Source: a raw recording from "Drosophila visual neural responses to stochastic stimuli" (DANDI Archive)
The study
The authors altered ion channel expression in single neuron types of the fly's motion-detection circuit to ask how the timing of excitatory and inhibitory inputs relates to the speed tuning of direction-selective T4 (light edges) and T5 (dark edges) cells. T4 receives excitation from Mi1 and Tm3 and inhibition from Mi4 and CT1.

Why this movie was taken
It is one recording of many, from a female fly that, going by its label (T4T5_GC6f_Mi1), is a genetic control: Mi1 driver, no manipulation. The optic lobe of a living fly was imaged by two-photon microscopy (930 nm); T4 and T5 carry GCaMP6f, brighter as calcium rises. Left: fluorescence, fixed contrast. Right: dF/F against each pixel's 25th percentile in the clip, black -25.6% to white +286.4%, dim pixels damped. The clip covers the first 780 of 12762 raw frames, 4 averaged per frame: 195 frames, 0 to 59.69 s at the stated 13 Hz (a series header says 3 Hz, taken to be an error). Visual stimuli were used in the session, but what was shown in this clip is not stored. Stripes or uniform flicker are probably stray stimulus light. Frames appear already motion-corrected, which can leave black margins and jumps; bleaching is uncorrected. Scale not recorded; the view may be rotated or mirrored.

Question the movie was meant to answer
Does calcium in T4 and T5 neurons of a control fly change during the session, and if so where and when?

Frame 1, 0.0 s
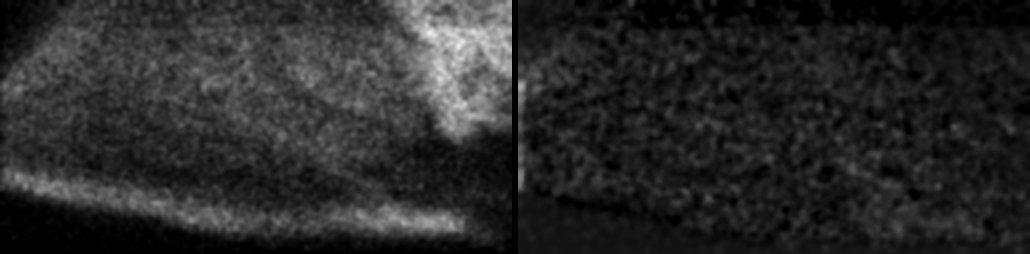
T4 and T5 are the fly's first strongly direction-selective motion neurons. T4 dendrites in the innermost medulla layer compare excitation from Mi1 and Tm3 with inhibition from Mi4 and CT1, arriving from neighbouring points in visual space; T5 does the equivalent for dark edges in the outermost lobula layer. From other work, both types send axons to the lobula plate, where terminals sort into four layers by preferred direction [PMC6361130], and an edge moving that way depolarizes the cell, opens voltage-gated calcium channels and brightens GCaMP6f. This control fly shows how the circuit behaves when Mi1's channels are left unaltered, the baseline for asking whether input timing sets speed tuning.

The broad, grainy, moderately fluorescent neuropil is probably the lobula plate, packed with terminals too fine to resolve. The thin bright band along its border could be a dendritic layer, and the brighter, mottled mass at the opposite corner may be cell bodies or another dense arbor; anatomy alone does not settle either.

Most of the neuropil appears near resting calcium, with low, speckled dF/F. The far end of the border band, beneath the bright mass, is however slightly raised, and a faint oblique streak runs from it into the neuropil, so a few cells may be weakly active; the tissue is not yet fully settled, so this is uncertain. The bright left-border pixels are likely a registration artifact. Resting fluorescence reflects indicator level and arbor density as well as calcium, so brightness here does not mean activity.

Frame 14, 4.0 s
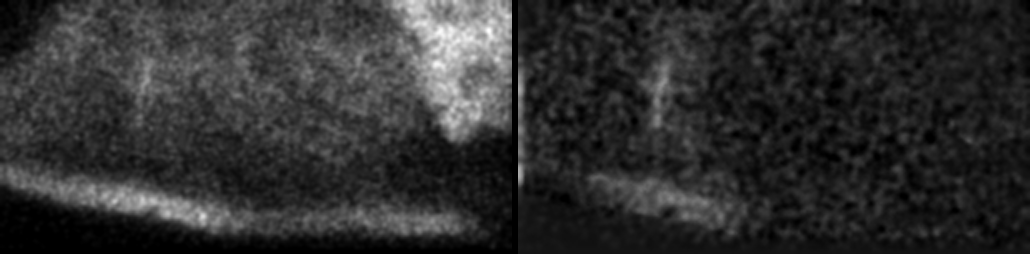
Small groups of T4/T5 processes are now raising their calcium at different places and times, while most of the arbor stays near rest. The faint signal at the band's far end lasts only about a second. By 0.3 s a patch inside the broad neuropil and another along its outer edge brighten; the inner patch fades over the next second or so, and the edge patch weakens after 1.2 s and is gone by 2.8 s. Both are diffuse and appear just as the tissue settles, so a slight focus change may contribute. From 3.4 s one stretch of the thin border band rises, and by 4.0 s it is clearly brighter, joined from 3.7 s by a narrow streak in the neuropil facing it. The rest of the band does not follow, which argues against tissue movement or stray light and for calcium entry.

T4 and T5 arbors are retinotopic, so such patches probably mark neurons viewing a restricted part of visual space, driven by local contrast or motion. The streak may be one or a few neurites running across the neuropil; whether they belong to the same cells as the active band segment cannot be told. Without the stimulus record, spontaneous activity remains possible.

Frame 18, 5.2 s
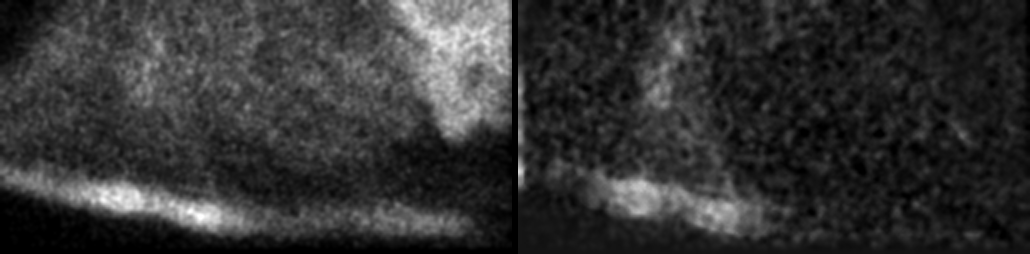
The active T4/T5 processes in the border band separate into two groups with different time courses. Between 4.0 and 4.6 s the whole segment brightens fairly evenly; by 4.9 s two foci stand out. The first, nearer the end away from the bright mass, has almost levelled off, while the second is still climbing steeply at 5.2 s. The stretch between them lags, and the rest of the band stays near rest. Because GCaMP6f can rise within a few hundred milliseconds, a climb lasting more than a second suggests continuing or repeated drive rather than one brief input. Two sets of neighbouring columns are probably being driven more strongly than those between them, perhaps by separate contrast features or a spreading stimulus.

In the facing neuropil, the streak broadens and lengthens into several processes by 4.6 s, peaks by 4.9 s, then softens at 5.2 s. A faint, diffuse signal now spans the gap between band and neuropil, sharpening by 5.2 s into a barely visible line above the second focus. This strengthens the case for a shared retinotopic location, with dendrites in the band and axons or terminals in the neuropil.

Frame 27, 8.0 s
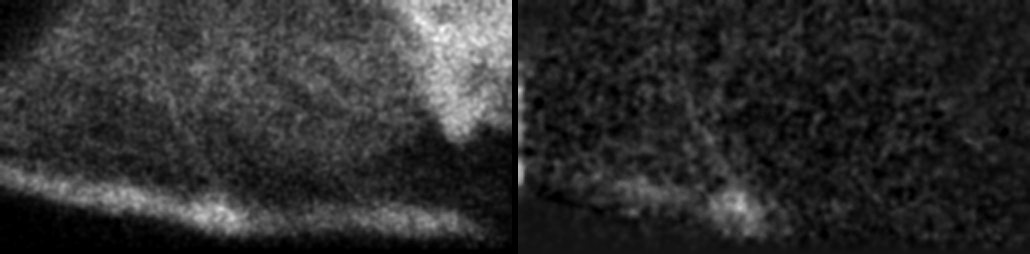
The second group of T4/T5 processes now becomes the dominant one, while the first keeps responding beside it and both end together. The second focus strengthens to a plateau between about 6.2 and 7.1 s, and its centre edges farther from the first. The first slips only slightly from its peak and holds most of its signal until 7.4 s; then both fall sharply, losing about half or more by 8.0 s. The surrounding anatomy stays in place, so different processes are being recruited. Drive has therefore been added in neighbouring columns rather than simply handed on, which separately timed local inputs explain better than one narrow feature leaving the first site. The shared fall probably reflects calcium clearance once drive ends.

From 5.5 s a thin oblique neurite bundle lights up between the second focus and the neuropil, is clear through 7.1 s, and dims along with the focus. It favours a dendritic band sending axons to lobula plate terminals. The original neuropil patch fades earlier than either focus, halving by about 6.8 s while the first focus is still strong, so terminals and presumed dendrites do not follow the same time course here; part of the terminal field may have left the response or lie out of plane.

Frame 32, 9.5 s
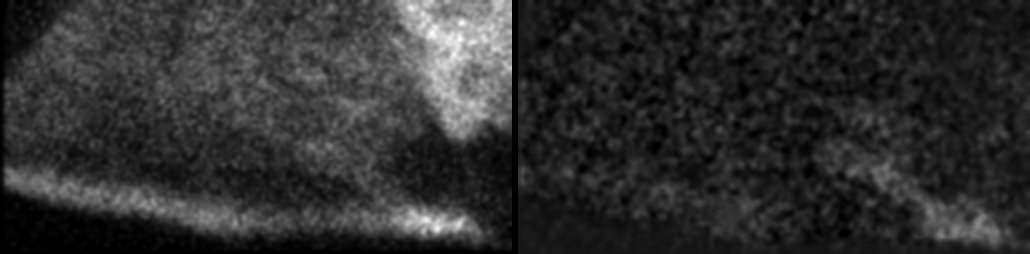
A new group of T4/T5 neurons takes over as the previous one returns toward rest. The second focus loses most of its remaining signal by 8.9 to 9.2 s, with a faint trace of its neurite bundle lasting until about 8.9 s, as expected when calcium is pumped out after the drive ends. At 9.2 s the far end of the border band begins to rise faintly, and by 9.5 s it is clearly active, along with a broad oblique bundle reaching into the neuropil.

Band, bundle and neuropil brighten together within about 0.3 s, too fast here to show which leads. This second band-to-neuropil link, slanting the same way as the first, strengthens the case for ordered, retinotopic axons joining dendrites to lobula plate terminals.

Activity has again moved along the band in the same direction, but the stretch between stayed near rest. A separate local stimulus therefore fits better than one smooth sweep, though spontaneous activity is not excluded.

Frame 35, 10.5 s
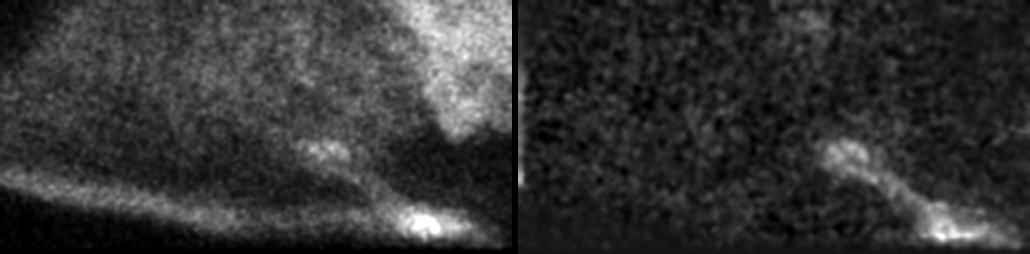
The newest group of T4/T5 neurons loads calcium along its whole length, from band through neurite bundle to neuropil, and then begins to ease. The steepest gain comes by 9.8 s and the band's outer tip peaks at 9.8 to 10.2 s. After that the activity mainly concentrates: the broad signal in the neuropil gathers by 10.5 s into a compact patch where the bundle ends, while the outermost tip falls by almost a third and the band's peak edges slightly back toward the earlier foci. The surrounding tissue holds its place, so neighbouring cells are probably being recruited, now opposite to the earlier progression, which further weakens a single smooth sweep.

The compact patch is probably a cluster of axon terminals, where calcium entry would drive transmitter release; in other work these terminals are cholinergic [PMC5042512] and contact lobula plate motion-integrating neurons [PMC6361130]. Its restriction to one depth would fit a single direction-tuned layer, though no layers are resolved.

A small, faint patch deeper in the neuropil also rises from 10.2 s, without a visible link to this bundle. The rest stays near rest.

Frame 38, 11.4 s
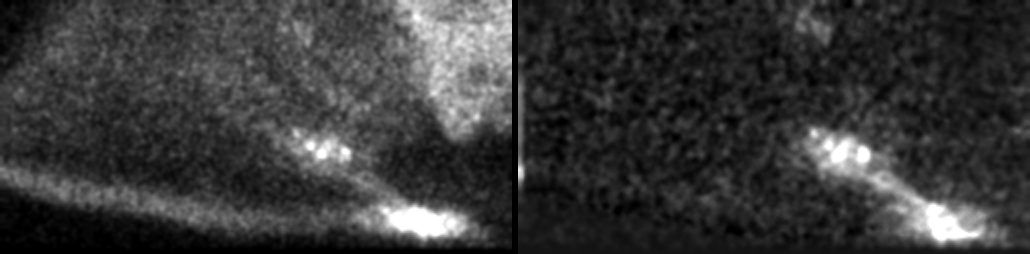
The T4/T5 group at the end of the band gives a second, stronger calcium pulse. Band and terminal patch both dim by 10.8 s. By 11.1 s the band's outer tip and the terminals have recovered fully, while the stretch nearer the earlier foci lags; at 11.4 s that inner stretch more than doubles and the terminals surge beyond their earlier level. Neighbouring tissue stays steady, so renewed drive fits better than a focus shift.

Different cells probably carry the two phases. At 10.8 to 11.1 s, activity leans toward the band's outer tip, and a second lobe appears beside the terminal patch. At 11.4 s that lobe fades while both ends shift back toward the earlier foci. These matched shifts strengthen the case for retinotopic wiring through the bundle.

The terminal patch now resolves into several bright puncta, probably axonal boutons or small clusters of them, where calcium enters near release sites. The faint deeper patch persists, still unlinked; the rest of the arbor stays near rest.

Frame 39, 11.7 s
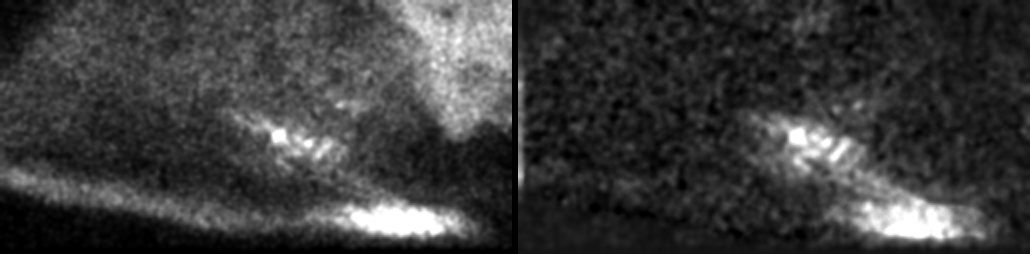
The second pulse now spreads to neighbouring T4/T5 cells: in the border band the peak moves toward the earlier foci and the active stretch widens that way, while the outermost tip has already lost over a third of its signal. The terminals move the same way. The bouton-like spot nearest the band dims, a new spot at the far side becomes the brightest, and a fainter tail extends beyond it. Surrounding anatomy holds its place, so new processes are being recruited. The bundle between them changes from one distinct strand to a broader, fainter fan, as expected if more axons now share the calcium signal.

This continues the shift begun by 11.4 s, so drive progressing across adjacent columns, perhaps from a moving edge, now looks more likely within this group. But the terminal shift also runs partly along the bundle, so some new spots could be deeper boutons of already active axons.

Two faint spots appear beside the terminals, while the deeper patch weakens; neither is visibly linked to the bundle.

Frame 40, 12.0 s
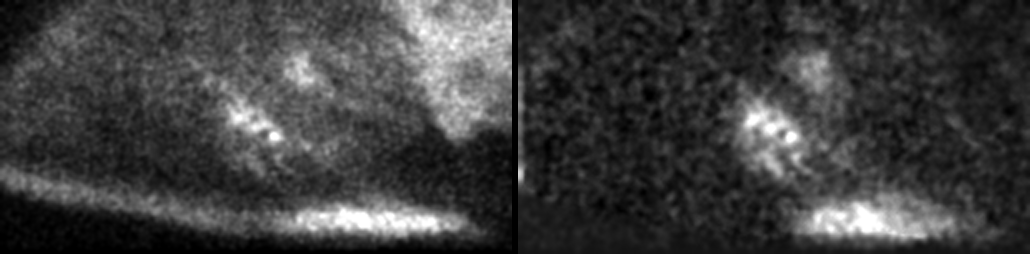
The active T4/T5 population now passes its response to the next set of neighbours. In the border band, calcium falls in the outer part while the peak moves farther toward the earlier foci. In the neuropil, the boutons nearest the band lose most of their signal; the previously brightest spot remains as one of three puncta in a row, with the other two newly bright beyond it. The surrounding anatomy stays put. Boutons on the same axons would be expected to brighten and fade together, so this handover favours successive neurons, probably driven by an edge or other contrast moving across adjacent columns.

The bundle has largely faded although both ends are active. The new cells' axons may run outside the focal plane.

A patch deeper in the neuropil also brightens clearly. Because it lies farther along from the faint spots seen at 11.7 s, in roughly the direction the terminals moved, it could be a second lobula plate layer following the same drive, but no link to the band is visible.

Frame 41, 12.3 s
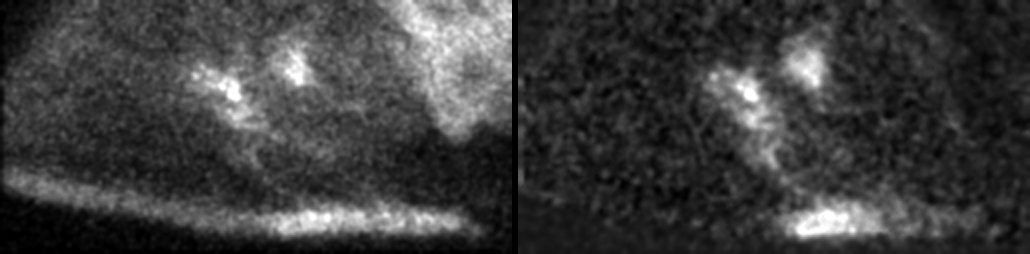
The drive on the T4/T5 neurons moves on by another step, and this time the axonal link is visible again. In the border band, calcium keeps falling in the outer part while the peak advances toward the earlier foci. In the neuropil, of the three bouton-like spots, the one nearest the band's outer end is almost gone and the other two have dimmed. A new spot beyond them is now the brightest, with fainter ones farther on. Band and terminals have now shifted together over several steps, which fits an edge crossing adjacent columns better than unordered spontaneous firing.

A thin oblique neurite bundle again joins the active band to the terminals, so at least some of the new cells' axons do lie in the focal plane.

The deeper patch gains strongly, with a compact bright core. Its rise alongside this handover fits a second lobula plate layer sharing the drive, perhaps cells with a different preferred direction, but it remains unlinked to the band.

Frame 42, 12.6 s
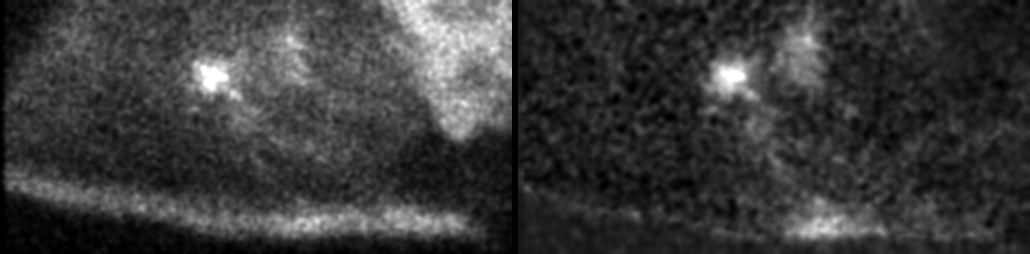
The drive to the T4/T5 dendrites is now waning, while calcium concentrates in the next cluster of terminals. The border band's active segment loses about 40% of its signal in 0.3 s and stops advancing, though it is still clearly active. In the neuropil, the spot that was brightest at 12.3 s is nearly gone, and a compact patch just beyond it, faint before, now dominates. The bright mass nearby stays in place, so neighbouring terminals have taken over. A thin rim along the band suggests slight tissue movement, but too little to explain these changes.

Band and terminals therefore no longer shift in step. The terminals may hold calcium longer than the dendrites, or the last cells' dendrites may lie outside the focal plane. The neurite bundle fades to a trace.

The deeper patch loses its bright core, but its far side rises, so its activity also moves away from the band, in the same direction as the main terminals. If it is a second lobula plate layer, its terminals are being recruited by the same travelling drive.

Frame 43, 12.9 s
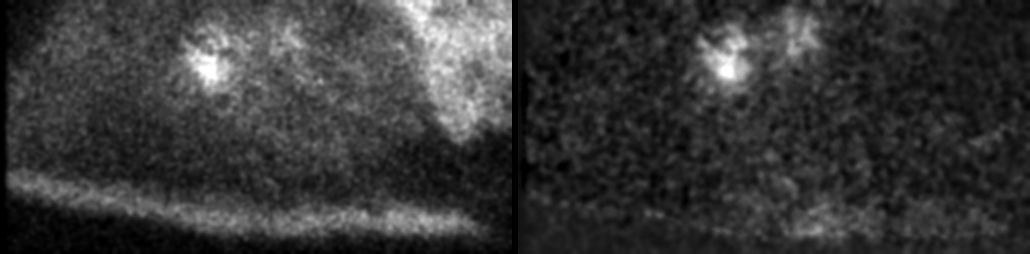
The T4/T5 terminals now stay loaded with calcium while their presumed dendrites keep losing it. The border band's active segment has fallen to about a third of its peak without moving, and the trail of neurites leading from the terminals toward it has faded out. In the neuropil, the compact cluster keeps a bright core in nearly the same place, but two new lobes light up on its far side, away from the band. Slow calcium clearance could explain the lasting core but not the new lobes, so some terminals are probably still being driven, perhaps by cells whose dendrites lie outside the focal plane.

The deeper patch loses calcium mainly on its band-facing side, while its far side holds. Both patches therefore continue to shift away from the band together. Shared retinotopic drive could do this, and since the neighbouring bright mass barely moves, tissue shift alone is unlikely, though a slight focus change could contribute.

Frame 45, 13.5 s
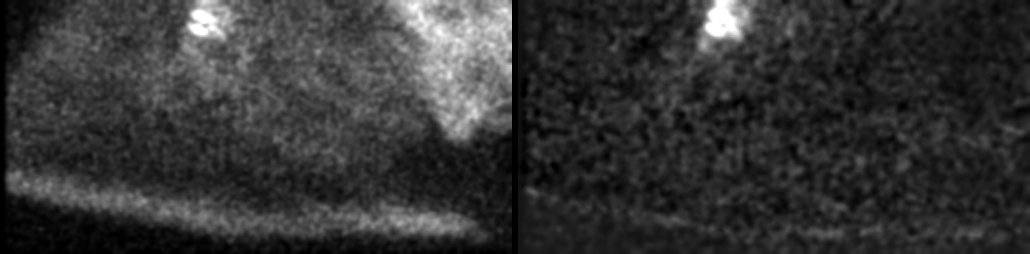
The drive reaches a further set of T4/T5 terminals, which respond strongly while the border band approaches rest. By 13.2 s the previous core has lost most of its calcium, and both far-side lobes brighten, the stronger one becoming the new peak. By 13.5 s these give way to an even brighter group of bouton-like puncta farther from the band, at the limit of the imaged area. The neighbouring bright mass stays put, so successive terminals are being recruited, as expected if a contrast edge is still crossing visual space. A faint background light, present even outside the tissue, has also risen steadily since about 9 s. It is probably stray light from the display, and would fit a bright edge slowly covering the screen, the stimulus T4 prefers in other work [PMC5582866].

The rapid loss of the old core weakens my earlier suggestion that terminals simply hold calcium longer than dendrites. These axons probably belong to cells whose dendrites lie outside the focal plane.

The deeper patch shifts farther from the band at 13.2 s and is nearly gone by 13.5 s, either because its drive ended or because its activity moved beyond the imaged area.

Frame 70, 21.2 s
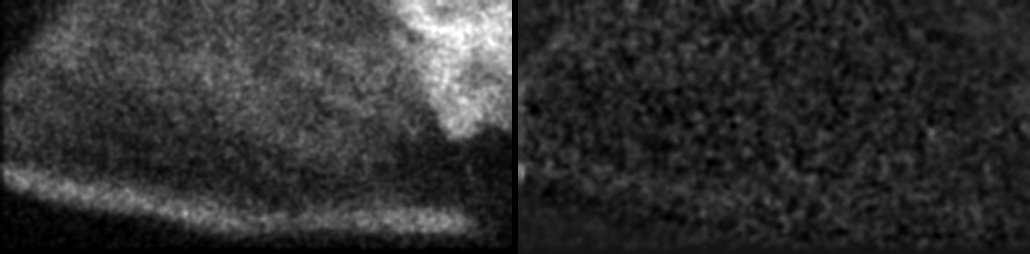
The T4/T5 population falls back to rest, with only brief local responses on the way. The strongly loaded terminals keep shifting away from the band until 14.5 s, when the last of them sit right at the border of the imaged area, and nothing is left by 14.8 s. The activity therefore probably moved out of view as well as decaying. The background light reaches a plateau at about 14 s and stays there until about 20 s, long after the cells fall quiet, so it is light rather than scattered GCaMP6f signal. Cells driven by a bright edge that has finished passing would be expected to stop, since T4/T5 respond mainly to change and motion.

From 15.4 s a short stretch midway along the border band brightens, at the site of the second focus seen near 7 s. It peaks at 16.3 s and has lost most of its signal by 17.2 s. A weak, diffuse rise accompanies it in the facing neuropil, where terminals responded from 4 to 7 s, which supports the same retinotopic pairing. A weaker rise at nearly the same band site peaks at 20.3 s and is gone by 21.2 s. A few dendrites were probably driven briefly; spontaneous activity is equally possible.

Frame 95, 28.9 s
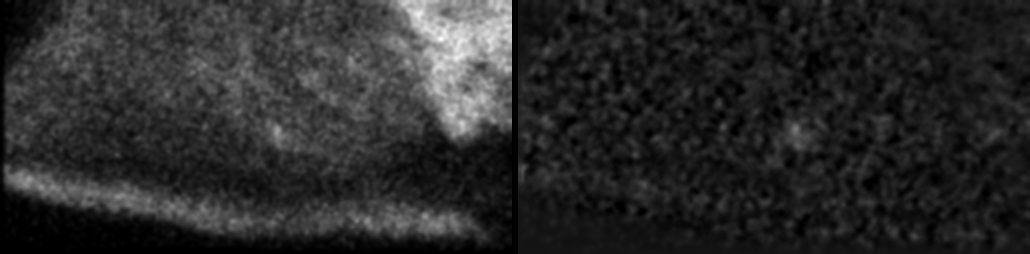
A few T4/T5 processes respond briefly while most of the population stays near resting calcium, first in the border band and then in the neuropil. From 22.2 s a short stretch midway along the band brightens, peaks at 23.1 s and is gone by about 24 s. As it fades, a faint, diffuse patch brightens deep in the neuropil, near the bright mass, peaking at 24.0 s and gone by 24.9 s. Meanwhile the background light falls, from about 21 to 27 s, as if a dark edge were crossing the screen. In other work dark edges drive T5 rather than T4 [PMC5582866], so the patch could be T5 terminals whose lobula dendrites lie out of plane.

After a quiet spell, a compact group of bouton-like puncta brightens at the neuropil's band-facing edge by 27.7 s and persists, dimmer, at 28.9 s, while the band stays near rest. Terminals at this site also took part at 11.7 s. The dendrites feeding the puncta are not visible now, which supports the earlier suggestion that terminals can be active without a visible dendritic source. Weak, isolated events like these fit either local visual contrast or spontaneous activity.

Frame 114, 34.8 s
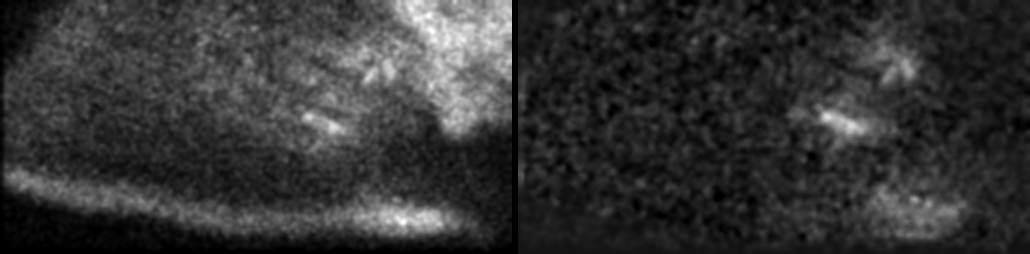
A second travelling response crosses the T4/T5 arbors, and this time it runs the other way. The band-facing puncta are gone by 29.5 s, flicker again at the same site at 30.2 to 30.8 s, and a spot lights up at the deep border of the imaged area at 31.4 to 31.7 s. From 32.9 s a cluster of puncta enters at that deep border and its peak moves steadily toward the band, through 33.8 and 34.2 s, ending at 34.8 s as an elongated, bouton-like cluster facing the band's far end. Around 12 to 13.5 s the terminals had moved away from the band. The border band joins at 34.5 s, and its peak moves toward the outer tip, also the reverse of before. A third patch near the bright mass brightens with it.

The background light has been rising again since about 32 s, so a bright edge moving in a different direction is the likeliest drive, although the stimulus itself is not recorded. The new terminal trail lies between the earlier trail and the deeper patch. That would fit a neighbouring lobula plate layer tuned to another direction, since the four T4/T5 subtypes prefer four cardinal directions and end in separate layers [PMC6361130], but no layers are resolved.

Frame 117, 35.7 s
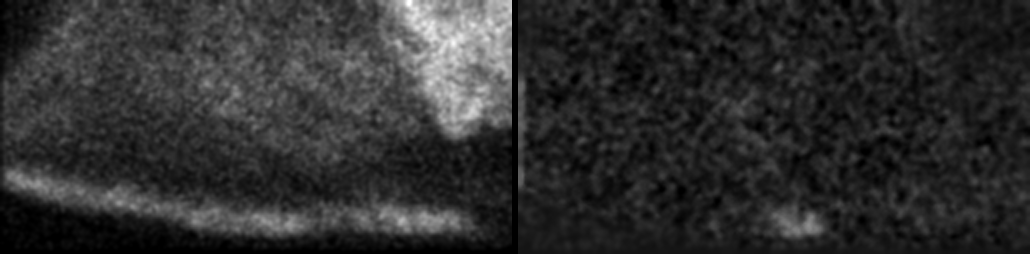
The travelling T4/T5 response finishes its outward run along the band and collapses within a second, while a separate group of presumed dendrites nearer mid-band takes over. By 35.1 s the elongated terminal cluster is only weak, diffuse signal and the third patch is a trace, while the band's peak has moved still closer to the outer tip. That end weakens by 35.4 s and is close to rest by 35.7 s. So here the terminals do not outlast the dendrites, although a slight focus change may have sharpened the 0.3 s terminal drop. The background light keeps rising, so the outward run still fits an edge crossing adjacent columns.

Meanwhile the mid-band focus appears faintly at 35.1 s, strengthens by 35.4 s and persists at 35.7 s without moving. The travelling response was heading away from this site, so a second local input, or a different set of direction-tuned cells, fits better than the same sweep or tissue movement. No clear terminals accompany it; its axons may lie out of plane, or the drive may be too weak to show there.

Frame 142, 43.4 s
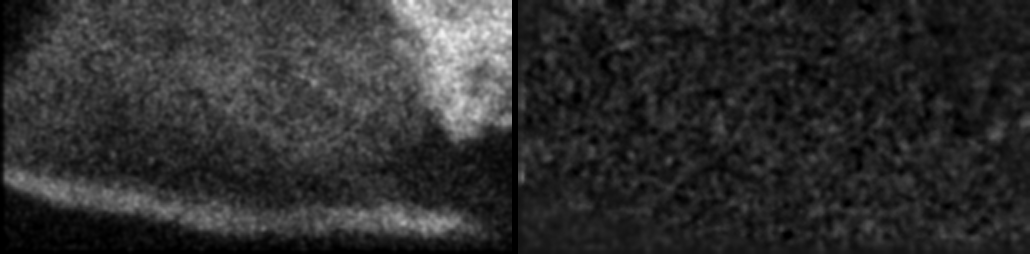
Calcium drive reaches a third group of presumed T4/T5 dendrites before the population settles back toward rest. The mid-band focus fades slowly, and from 36.6 s a new focus brightens in the border band nearer the end away from the bright mass. It peaks at about 37.2 to 37.5 s in nearly the same place and is gone by 39.4 s, as expected if calcium is cleared once input stops. Mid-band and then this site respond in order, but each focus stays still, and the far-end response before them ran the opposite way, so successive local inputs or spontaneous activity fit at least as well as one feature crossing the whole band.

No clear terminals accompany this focus. At 41.2 to 41.8 s a weak spot appears midway along the band. From 41.5 s a single bouton-like spot brightens in the neuropil's band-facing part, at the site of the puncta seen at 27.7 and 30.5 s, followed by a weak rise in the band's nearer far half and a faint oblique haze between them at 42.5 to 42.8 s. All are back near background by 43.4 s. A few axons probably fired briefly, and the haze hints at dendrites in that part of the band. The light meanwhile stays at its high plateau.

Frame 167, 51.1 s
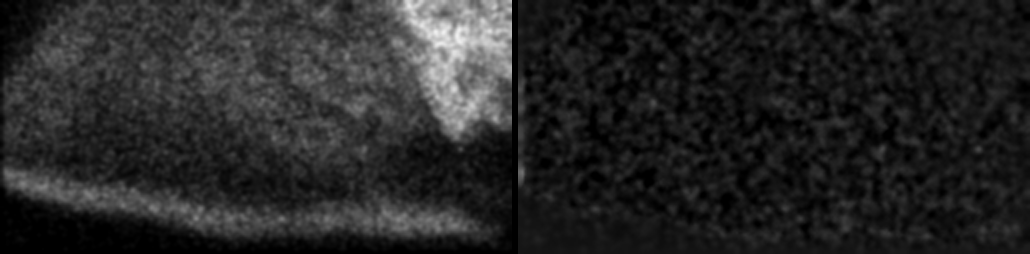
The T4/T5 population stays near resting calcium for almost the whole interval. No stretch of the border band, neurite bundle or compact group of terminals clearly rises above the scattered, noise-like grain in dF/F; at most a faint, diffuse brightening appears deep in the neuropil at 45.2 to 45.8 s. A thin line along the outer edge of the band, the side away from the neuropil, at 45.8 s and again at 49.8 s, follows the anatomical boundary rather than filling a patch of columns, so slight tissue movement explains it better than calcium entry.

The resting fluorescence of band, neuropil and bright mass persists, so the indicator and arbors are still present and the cells are simply not being driven enough to show. The background light falls again from about 44 to 49 s, as it did from 21 to 27 s, and neither fall brings more than weak responses here, whereas both earlier rises brought strong ones. That would fit a plane containing mainly T4 dendrites, with T5 dendrites elsewhere, although the direction of any dark edge could matter as much as its polarity. A stimulus outside these cells' receptive fields remains possible.

